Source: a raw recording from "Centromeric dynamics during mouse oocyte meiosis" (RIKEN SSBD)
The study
The collection covers SUMO, PIAS ligases, Sgo2 and PP2A at centromeres, and centromeric cohesion, in live mouse oocytes. As general background, Rec8 is a meiotic cohesin subunit that can be cut by separase.

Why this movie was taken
It is one of several recordings of oocytes expressing dominant-negative PIAS tethered to kinetochores through a Rec8 fragment and CENP-C. Here the fragment is, by its name, non-cleavable, Rec8f(nc); others in the set use a cleavable one. Left panel: fluorescence, a maximum projection of 10 planes 2.6 µm apart; green is mNeonGreen on the fusion, magenta is H2B-mCherry (chromosomes). Right panel: transmitted light, middle plane only. Field 30 µm, 0.119 µm per pixel; 147 frames about 6.02 min apart, 0 to 879 min. The meiotic stage at the first frame is not recorded. Projection hides depth, and fast events can fall between frames. Whole-field jumps are probably re-centring of the microscope. Images are smoothed, contrast is fixed per channel for this movie, so a weak channel may show mostly background, and bleaching is uncorrected.

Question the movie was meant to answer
With this non-cleavable fusion, where and when is the green signal seen, and how do the chromosomes behave over time? (Inferred from the record.)

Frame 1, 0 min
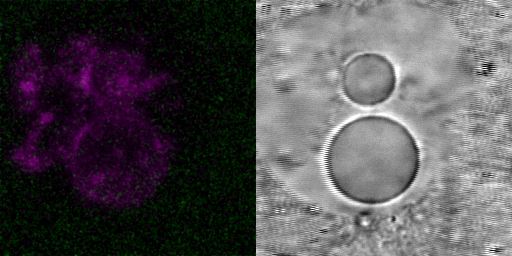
This is a fully grown mouse oocyte still held in prophase I of meiosis. Its nucleus, the germinal vesicle, is intact: transmitted light shows smooth nucleoplasm set apart from granular cytoplasm, with two large spherical nucleoli inside. H2B-mCherry shows chromatin still decondensed, spread in hazy patches with a few denser clumps and a partial rim along the larger nucleolus, and no separate bivalents.

Normally, Cdk1 activation ends the arrest. The envelope breaks down, chromosomes condense and a spindle aligns the bivalents. Separase then cuts Rec8 along the arms so that homologs part, while Sgo2–PP2A protects centromeric Rec8 and keeps sister chromatids together until meiosis II. PIAS proteins are SUMO ligases. The fusion should bring a dominant-negative PIAS to kinetochores through CENP-C, probably to oppose SUMOylation there. Its Rec8 linker, non-cleavable by name, should keep that tether in place even once separase is active. Endogenous Rec8 should still be cleavable, so the linker itself is not expected to lock the homologs together.

The mNeonGreen channel has no centromere-like foci on the chromatin. Its faint signal is about three times lower over the nucleus than over the surrounding cytoplasm, as expected if the fusion is made but kept out of the nucleus, although cytoplasmic autofluorescence would look the same.

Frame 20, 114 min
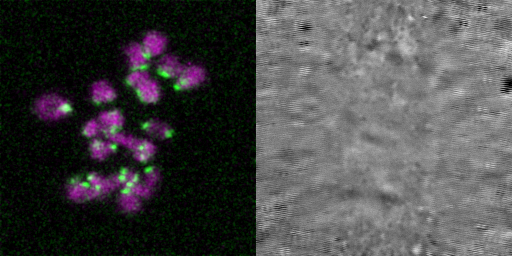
The oocyte has left prophase arrest and entered prometaphase I. The nucleus broke down between 24 and 36 min: at 24 min it was still bounded, with the smaller nucleolus fading; by 30 min both nucleoli had gone, the nuclear boundary was blurring and chromatin had gathered into thick threads, as expected if Cdk1 has switched on. By about 78 min the H2B-marked chromatin had shortened into compact, mostly separate bodies, probably bivalents.

The mNeonGreen fusion appeared as chromatin foci at 36 min, already about half as bright as they would become, and reached a plateau by about 54 min. Foci now sit at chromosome edges, and one small bivalent carries them at opposite ends, as expected for homologous centromeres and CENP-C targeting. Such fast loading, within about 20 min of breakdown, suggests that a ready cytoplasmic pool reached centromeres once the envelope opened, although centromere compaction or rising translation could contribute.

From 78 to 114 min the chromosomes spread into a loose, elongated group, with one bivalent off to the side and no metaphase plate. Microtubules of an assembling spindle, unlabelled here, are probably moving them.

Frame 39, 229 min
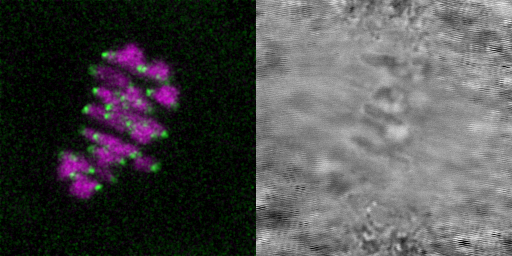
The oocyte has moved through prometaphase I, and its bivalents are now bi-orienting and congressing. Until about 169 min the H2B-marked chromosomes kept rearranging in loose clusters and arcs without a shared orientation, as expected while kinetochore attachments are still being made and corrected. Between 169 and 193 min the order changed quickly: many bivalents stretched into rods lying parallel to one another, several with mNeonGreen foci at opposite ends. Homologous kinetochores are therefore probably being pulled toward opposite poles, while chiasmata and arm cohesion hold the homologs together. Faint transmitted-light streaks run along the same axis, consistent with an unlabelled spindle.

By 229 min the group has narrowed along that axis into a broad, uneven band, with some bivalents still offset, so alignment is incomplete. The fusion stays at centromeres throughout and has not blocked chromosome stretching or congression; without a control, a delay cannot be judged. No homologs have visibly separated.

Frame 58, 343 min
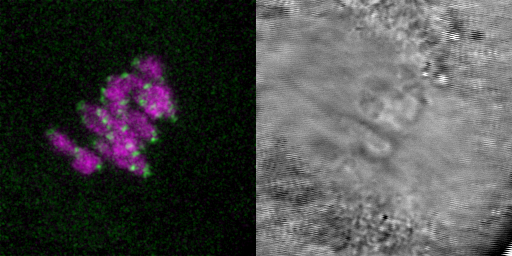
The oocyte is still in late prometaphase I: most bivalents are bi-oriented, but they have not settled into a tight metaphase plate. Different bivalents leave the main group at different times. One lay well off to one side at 247 min, the group was more compact by 265 min, and others were displaced toward either side from 289 to 325 min. At 343 min the mass is denser, but one or two bivalents still lag. Many remain stretched along the common axis with mNeonGreen foci at their ends, so kinetochore pulling and homolog cohesion persist. Unstable or unbalanced attachments could explain the wandering, and any link to the fusion needs a control.

No coordinated anaphase occurs, suggesting that separase is not yet broadly active. Centromeric foci have dimmed gradually since early prometaphase, to a little over half their 54–66 min brightness by 343 min, while H2B stays steady. Bleaching or slow loss of the fusion could explain this decline better than a change of depth, which would dim H2B too. A probable cell edge appears along the spindle axis from 325 min, consistent with spindle migration toward the cortex, though field re-centring complicates this.

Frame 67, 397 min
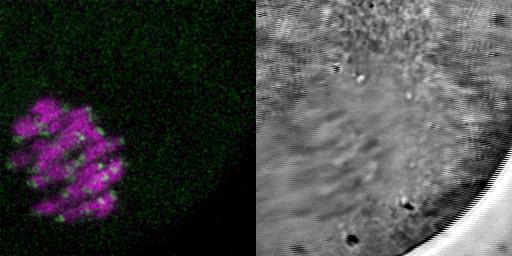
The bivalents have come under strong, coordinated bipolar tension, and the oocyte may be at the brink of anaphase I. Until 373 min they stayed in a loose, uneven group, with one still well apart carrying mNeonGreen foci at both ends. From 379 min they drew out into long parallel rods, and by 397 min the rods span almost the whole width of the group, with many foci near its two edges. Kinetochore fibres are probably pulling homologs apart against remaining arm cohesion or chiasmata. Early cohesin cleavage would look similar, but no gap divides two chromosome sets, so segregation is not yet shown.

The chromosome axis and matching transmitted-light streaks swing by roughly 100°, mostly after 373 min, ending nearly parallel to the nearby cell edge. The spindle or whole oocyte has turned, which weakens the earlier hint of pole-first migration toward this cortex.

The foci hold a nearly steady brightness from 343 to 385 min, about half that of early prometaphase, then dip by 397 min. The fusion thus remains at centromeres under full tension, in smaller amount or partly bleached.

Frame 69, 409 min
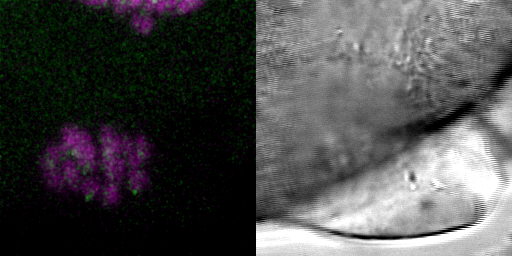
The oocyte has gone through anaphase I: homologs parted abruptly, and the first polar body is probably starting to form. By 403 min a narrow gap divided the H2B-marked chromosomes into two groups, and by 409 min well over 10 µm of clear cytoplasm lies between them. This suggests that APC/C activation released separase, which cut endogenous arm Rec8, letting the spindle pull homologs apart. The non-cleavable fusion did not prevent this.

mNeonGreen foci lie along the poleward edge of one group at 403 min, as expected for centromeres leading, and some persist at 409 min. The fusion therefore outlasts homolog separation. That fits an uncut linker but does not prove one, because oocytes expressing the cleavable fusion also keep foci through anaphase I. The dimming on the cortical group, with H2B also weaker, may reflect depth.

The separation axis swung from nearly parallel to the cortex to pointing into it. One group now partly overlaps a pale cortical lobe, probably an emerging polar body, although completed cytokinesis is not shown. One chromosome trails the inner group, but that group is partly out of view, so accurate segregation cannot be judged.

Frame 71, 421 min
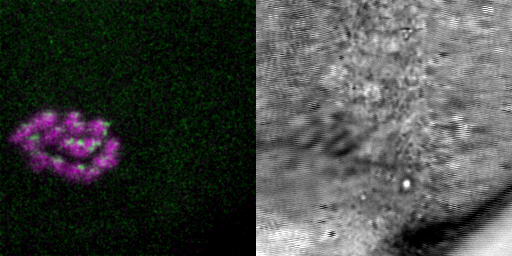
The oocyte is passing from anaphase/telophase I toward meiosis II, and the chromosome set it keeps is gathering together. At 415 min the inner set comes fully into view as lumpy, condensed chromosomes in granular cytoplasm, while the other set lies over 20 µm away, overlapping the pale cortical lobe. That supports polar body formation, but the outer set is out of view by 421 min, probably through re-centring, and abscission is not shown.

The inner set closes into a compact oval ring by 421 min, and the straggler seen at 409 min no longer stands apart. It stays condensed, with no nucleus re-forming, as expected if Cdk1 activity recovers and the oocyte skips interphase.

mNeonGreen foci are distinct on these chromosomes, many facing the ring's interior, and about as bright as just before anaphase. The egg's centromeres therefore kept most of their fusion through homolog separation; the dim group at 409 min was mainly the cortical set, so the two are not directly comparable. No single chromatids are clearly scattered, consistent with retained sister cohesion, but crowding prevents counting.

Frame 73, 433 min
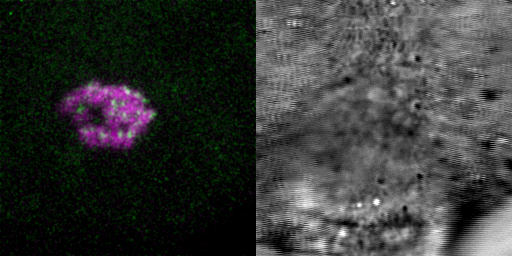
The egg-side chromosomes are drawing closer together in late telophase I or the switch into meiosis II. Their oval ring shortens from roughly 13 to 11 µm. At 427 min individual chromosomes still bulge from it with clefts between them, but by 433 min many have merged into one flank, leaving a small off-centre hole. The shrinking remnant of the first spindle probably lets them cluster, although a tilt of the ring would also shorten and crowd it in projection. The softer H2B-mCherry outlines could reflect this packing or slight loosening of chromatin; no nucleus re-forms and no new plate is seen.

The mNeonGreen fusion remains at centromeres, in numerous small foci spread over the mass, including its outer edge. The inward bias noted at 421 min therefore does not persist, probably as chromosomes shift or the ring turns. Sister centromeres cannot be paired reliably here, so cohesion remains untested, and the polar-body set stays out of view.

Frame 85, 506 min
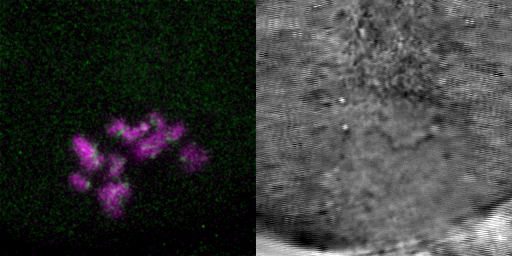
The oocyte has probably entered prometaphase II: the egg-side chromosomes first pack together, then break out as a second spindle starts to act on them. The ring closes into a dense mass by 446–458 min, probably as the first spindle finishes disassembling. It never decondenses into a nucleus, which supports a direct passage into meiosis II. By 482 min the mass is a bar about 13 µm long. This could be a disc turning edge-on or an early plate, but mNeonGreen foci are scattered through it and it does not last.

The bar loosens into lobes by 494 min, and by 506 min the H2B-marked chromosomes lie in separate clumps spread over roughly 16 by 12 µm. New microtubules, unlabelled here, are probably pushing and pulling on them. No two opposing sets form; anaphase II is not expected, because mouse oocytes arrest at metaphase II until fertilization [PMC1794241].

mNeonGreen foci brighten as centromeres pack together at 470–482 min, then fall to about half by 500–506 min, with a smaller fall in H2B. Loss of overlap explains part of this. Sister kinetochores, which share one focus in meiosis I, are known to split in late telophase I [PMC8629431]; that would also dim each focus, as would loss of fusion. Premature sister separation could also cause such scattering, but overlap prevents counting chromatids.

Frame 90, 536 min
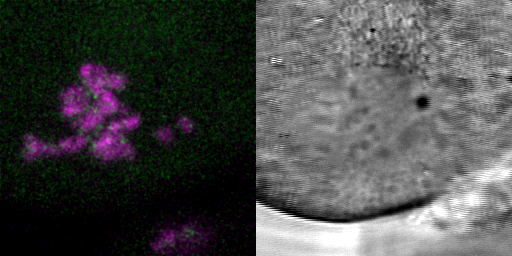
The oocyte is in prometaphase II, and a second spindle is probably starting to orient and gather the egg-side chromosomes, while one stray probably falls apart into its two sisters. By 512 min the clumps open into many separate bodies, and by 518 min several are rods lying roughly parallel to the nearby cortex. Some carry mNeonGreen at their inner ends, with arms pointing outward. This suits telocentric chromosomes held by central kinetochores, whereas poleward segregation should put centromeres in the lead.

By 530 min the main group has narrowed along the rod axis from about 14 to 9 µm, as in congression. Alignment then falters: at 536 min a chain of chromosomes trails to one side. On the other, the single outlier of 518–530 min, whose H2B signal had stayed constant, is replaced by two small bodies about 3 µm apart. Each carries roughly half the outlier's H2B. The simplest reading is a dyad whose sister chromatids have lost cohesion, although two equal, closely stacked strays moving apart would look the same.

The polar-body set is back in view beyond the egg's edge from 524 min, with foci by 530 min, strengthening the case for polar body extrusion and showing that the fusion persists in both sets.

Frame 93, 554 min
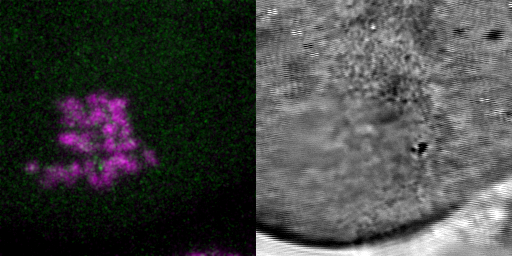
The oocyte remains in prometaphase II, and its second spindle is recovering stray chromosomes without yet forming a stable plate. The nearer of the two small bodies seen at 536 min reaches the main group's edge by 542 min. The other moves inward more slowly and touches the group by 554 min, so kinetochore capture or motor-driven congression is probably bringing them in. They return one at a time, so they are no longer tied to each other, as expected of the separated sisters their matched, half-sized H2B signals suggest. Two small independent dyads cannot be excluded.

On the opposite side the trailing chain persists, and by 554 min a small body lies just beyond its tip. This could be a single chromatid or a dyad seen end-on. The main group stays about 9 by 11 µm with clefts between clumps, and no two sets separate, so there is no anaphase II.

mNeonGreen foci remain on the egg-side chromosomes, though weak apart from one or two by 554 min. The polar-body set still carries foci at 548 min, before largely leaving view.

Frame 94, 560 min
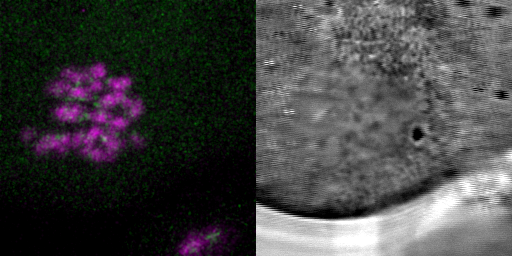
The oocyte is still in prometaphase II: its second spindle is keeping the chromosomes together but has not drawn them into a plate. The H2B-marked egg-side group loosens slightly, from roughly 9 by 11 to 11–12 µm across, and more individual chromosomes stand out with gaps between them. Changing microtubule forces probably rearrange them, although a tilt of the group could also open it up in projection.

The stray body that reached the group at 554 min now looks faint and just separate again, so its attachment was not clearly secured. The small body beyond the trailing chain also persists. Both are small enough to be single chromatids, but neither can be assigned with confidence.

mNeonGreen foci are slightly clearer on the egg-side chromosomes, many in the clefts inside the group, and are visible again on the polar-body set. The change is no larger than the ordinary scatter since 530 min, so the fusion stays at centromeres at a low, roughly constant level. Inward-facing centromeres and the lack of two parting sets argue against anaphase II.

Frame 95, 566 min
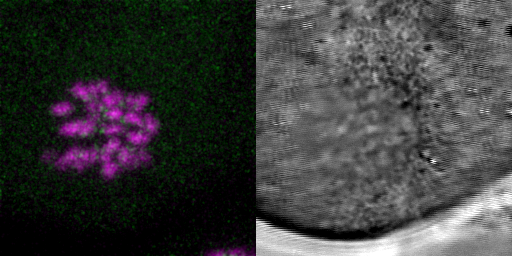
The oocyte is still in prometaphase II, and its second spindle is sorting chromosomes into a shared orientation without gathering them into a plate. The egg-side group stays about 12 µm across, but H2B outlines sharpen and more rods stand out, several lying roughly parallel to the cortex. On one side they point outward like fingers, one of them now set apart by a clear gap. Microtubule forces are probably turning and separating individual chromosomes, although better focus would also resolve them. Pale bodies at the same place in transmitted light suggest the chromosomes now lie nearer the middle plane, within cytoplasm largely free of granules, as expected for a spindle region.

The faint stray body meets the group's edge again, and the one beyond the trailing chain sits closer to it. Contact has come and gone before, so secure attachment remains unproven. mNeonGreen foci, though weak, persist mainly in the group's interior, with outward-pointing arms on both sides. That fits dyads with inward-facing centromeres, not sisters parting in anaphase II.

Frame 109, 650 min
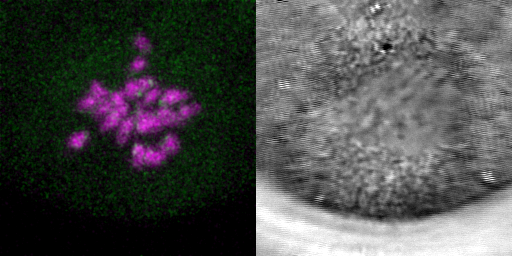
The oocyte is still in prometaphase II, and its second spindle is failing to hold the chromosomes in a stable plate. The trailing chain is last seen at 578 min. By 596–608 min, the H2B-marked group has opened into well-spaced rods, many tilted in one direction. Transmitted-light streaks share that tilt within the granule-free zone, as expected if spindle microtubules are orienting them.

Alignment does not follow. Small bodies lie on both sides by 620 min, and by 650 min a broad, uneven band about 14 µm long has two bodies in line on its inner side, another at one flank and a cluster split off toward the cortex. The recovery of strays suggested at 554 min was therefore not lasting. Unstable attachments or premature loss of sister cohesion could explain this; the small bodies could be single chromatids or dyads seen end-on. The unequal scatter does not look like anaphase II.

mNeonGreen foci, though weak, persist in the band, the cortical cluster and the flank outlier, so the fusion remains even on displaced chromosomes. Without a control, the scatter cannot be attributed to it.

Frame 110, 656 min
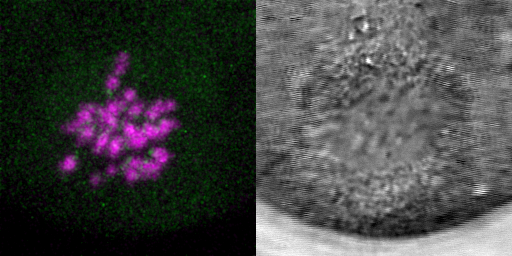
The oocyte is still in prometaphase II, and its chromosomes are dispersing further rather than returning to a plate. Two small, faint H2B-marked bodies now lie on the cortical side of the band, between the flank outlier and the cortical cluster, where none was visible at 650 min. Microtubule forces may have pulled them out of the band. They look smaller and dimmer than the outlier, so they could be single chromatids from sisters that lost cohesion; dyads seen end-on or near the limit of the imaged depth would look similar.

The two inner strays remain in line outside the band, while a third body begins to stand out at its inner edge. The cortical cluster lies slightly closer to the band, arguing against a steady two-way anaphase II. Granule-free cytoplasm with tilted streaks persists, so a spindle probably still surrounds the chromosomes.

mNeonGreen is weak but still detectable, most clearly on the cortical cluster's band-facing side, so some fusion remains on displaced chromosomes.

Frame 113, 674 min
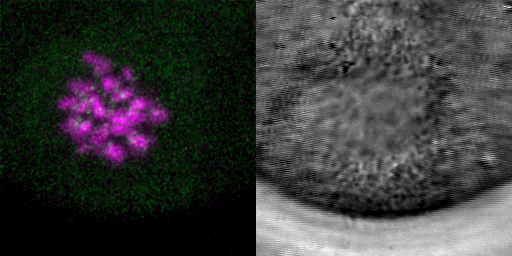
The oocyte is still in prometaphase II, and its second spindle is regathering the chromosomes, so the dispersal reported at 656 min was temporary. The flank outlier reaches the group's edge by 662 min, while the cortical cluster closes in and merges with the group by 668 min. The H2B-marked group shortens from about 16 to 13 µm between cortex and egg interior, becoming a rounded array of distinct chromosomes. The inner strays stay apart at 668 min but touch the group by 674 min, and the faint cortical bodies no longer stand apart.

Kinetochore capture and congression probably bring them in. The spindle may also be turning toward the viewer, because the tilted transmitted-light streaks fade and a plate seen face-on would look round; projection cannot separate the two. Either way, the convergence argues against anaphase II.

mNeonGreen foci stay weak but detectable across the group, with no clear change in brightness as the chromosomes gather. Centromeres thus keep a small, steady amount of fusion whether chromosomes are displaced or congressed. Sister cohesion remains untested.

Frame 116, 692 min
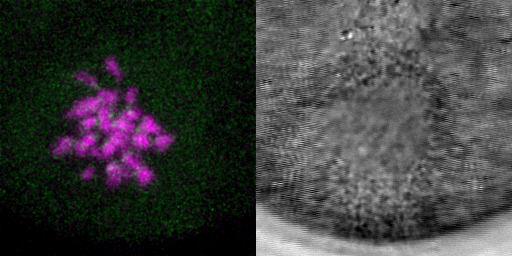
The oocyte is still in prometaphase II, and the regathering seen at 674 min has not held: chromosomes are again leaving the group, mainly toward the egg interior. A faint body stands about 5 µm from the group at 680 min. By 686 min three small H2B-marked bodies lie on that side, beyond a clear gap. By 692 min two remain there, nearer the group, and the third has probably rejoined its edge, while another small body appears on the cortical side.

Such rapid back-and-forth fits unstable kinetochore attachments or unbalanced motor forces in a spindle that still occupies the granule-free zone. Lost sister cohesion would also prevent lasting alignment. The 680 min stray and the cortical body carry only about a quarter to a third of an average chromosome's H2B, less than the smallest bivalent seen alone in meiosis I, at about half. That favours single chromatids, although depth could dim a small dyad. Most chromosomes stay in one loose, gapped group rather than splitting into two sets, so this is not an orderly anaphase II.

Weak mNeonGreen foci persist within the group; on the strays the signal is too faint to judge.

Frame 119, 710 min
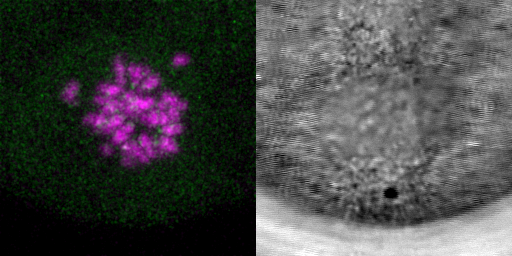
The oocyte is still in prometaphase II, and its second spindle is recovering some strays while losing others. By 698 min one of the two inner strays has probably rejoined the group, but a small body stands off the flank and another lies farther out on the cortical side. By 704 min the remaining inner stray touches the group and the cortical one is probably back near its edge, while a flank body is now about 4 µm out. At 710 min that body lies closer, and a new one has separated on the opposite flank. This turnover fits repeated attachment and loss more than permanent detachment of particular chromosomes.

The main H2B-marked group becomes rounder, roughly 12 by 13 µm, with gaps inside. It could be a loose plate seen nearly face-on; strays scattered around it again argue against anaphase II.

mNeonGreen foci persist weakly in the interior clefts. A possible focus on the cortical stray at 698 min suggests that displaced chromosomes can keep the fusion. The strays differ in H2B content, from about a third to two thirds of an average chromosome, so single chromatids and small dyads may both be among them.

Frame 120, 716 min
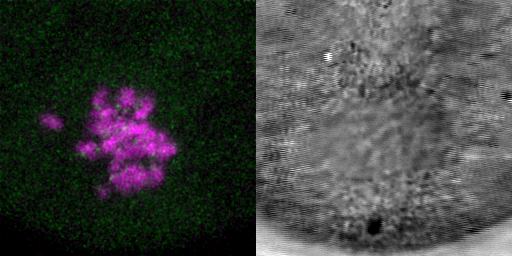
The oocyte is still in prometaphase II, and its second spindle is rearranging the chromosomes without improving alignment. The distal flank stray has probably rejoined the group's inner edge, because no body remains apart there. The opposite stray has not been recovered, and its gap to the group widens slightly, from about 2 to 3 µm. Below it, a clump that was part of the rounded edge now projects outward, so one chromosome is regained as others loosen.

The H2B-marked group breaks into lobes: a dense band across the middle, separate bodies on the inner side, and a cortical cluster partly set off by a cleft. It keeps its distance from the cortex, and the lobes stay joined along one flank, which argues for uneven kinetochore forces or tilt rather than anaphase II.

mNeonGreen foci remain weak in the clefts. The projecting clump may carry one on each side, as a dyad under tension would, but near-noise signal and overlap leave sister cohesion unresolved.

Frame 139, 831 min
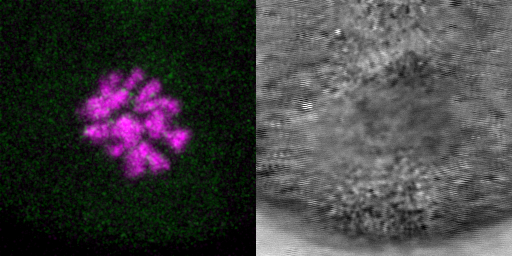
The oocyte is still in prometaphase II, and its second spindle has regathered the chromosomes after another round of scattering. At 735 min two bodies stand well off one flank. By 753 min the H2B-marked group has loosened into many separate rods across about 16 µm, and by 771 min three strays lie toward the egg interior and one toward the cortex. Fewer remain at 795 min, only small nearby bodies at 813 min, and none at 831 min.

The chromosomes now form a rounded array about 13 µm across, with several arms radiating from its rim. This could be a loose plate seen face-on, which would fit the fading transmitted-light streaks, but projection may hide strays along the viewing axis. The 674 min recovery also failed, so stable alignment is unproven. Repeated return suggests microtubules still capture strays; sister cohesion remains unresolved.

No two sets part, so anaphase II has not occurred. Weak mNeonGreen persists in interior clefts and at one rim chromosome's tip, as expected for a telocentric centromere.

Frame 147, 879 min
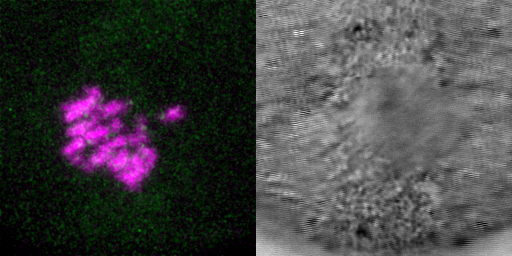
The oocyte ends the recording still in prometaphase II, with a bipolar-looking second spindle that orients most chromosomes but does not retain all of them. The round array loosens by 837 min and becomes an oblique band by 849 min. By 861 min many H2B-marked rods lie parallel across it, matching the transmitted-light streaks, which are clear at 873 min. The spindle has therefore probably turned side-on, supporting the face-on reading at 831 min; strays along the viewing axis could have been hidden then.

Strays appear on both sides of the band, roughly along the spindle axis. One small body moves about 4 µm out by 873 min and is absent at 879 min, perhaps regained or out of depth. Another remains apart at 879 min, with weak mNeonGreen on its band-facing side. A centromere facing the equator fits attempted congression better than poleward anaphase II movement.

The fusion persists to the end, but whether it causes this instability, or whether sister cohesion is lost, remains unresolved.

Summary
The oocyte resumes meiosis, divides once and then never holds all its chromosomes on a second plate. At 0 min, decondensed chromatin lies in an intact germinal vesicle. The envelope breaks down between 24 and 36 min, as expected from Cdk1 activation, and chromatin condenses into probable bivalents by about 78 min. An unlabelled spindle probably bi-orients these from 169–193 min, although alignment stays loose. Bivalents stretch strongly at 379–397 min, and homologs part by 403–409 min, presumably because separase cuts endogenous arm cohesin. One set goes toward a probable polar body. The egg's set closes into a ring at 421 min and a dense mass by 446–458 min, without forming a nucleus, so the oocyte passes directly toward meiosis II. From about 494 min the chromosomes scatter, one probable dyad splits in two by 536 min, and a second spindle repeatedly regathers strays, notably at 674 and 831 min. At 879 min most are rods sharing one orientation, but one body remains apart. No anaphase II occurs, which is normal: mouse oocytes wait at metaphase II for fertilization [PMC1794241]. The continuing loss of chromosomes from the group is the unusual part.

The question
The movie answers this partly. Centromere-like mNeonGreen foci are undetectable at 0 min, appear at 36 min and plateau by 54 min. They sit at opposite ends of bivalents in meiosis I, persist through homolog separation (403–409 min), appear on both chromosome sets (530–560 min) and remain to 879 min. They fade to about half by 343–385 min and about a quarter in meiosis II, while H2B does not fade, so depth is not the main cause. Bleaching, loss of fusion and splitting of sister kinetochores could all contribute. Persistence does not by itself prove an uncut linker: two recordings of the cleavable fusion also keep foci through anaphase I and fade similarly. Nor must the non-cleavable fusion prevent alignment. One sister oocyte forms a compact plate and another ends with no strays, whereas strays recur here to the end. Whether this oocyte's instability comes from the fusion needs oocytes without it.

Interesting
1. Strays leave and rejoin the group for over six hours, in changing places. At 536 min one outlier becomes two bodies of about half its H2B, and some later strays carry less than the smallest bivalent, so some sisters have probably separated early. Unstable attachments could add to this. The turnover is fairly certain; sister separation is likely but unproven. Finer 3D imaging with a tubulin marker, chromosome spreads that count sister centromeres, and control fusions would test it.

2. The chromosome axis swings roughly 100° mostly after 373 min, ending nearly parallel to the cortex at 397 min, then points into it by 409 min. This could be spindle rotation coupled to polar body extrusion, or the whole oocyte turning. The change is clear; the cause is uncertain. Wider-field imaging with spindle and actin markers, plus actin inhibition, would separate these.

3. Foci become detectable only around nuclear breakdown, here and in four sister recordings where breakdown comes at different times. Signal is also lower over the nucleus than the cytoplasm beforehand. A cytoplasmic pool probably gains access to centromeres then, but rising translation or centromere compaction is also possible. The timing is well supported; the cause is not. Holding oocytes in prophase, or blocking translation before release, with measured total fluorescence would test this.

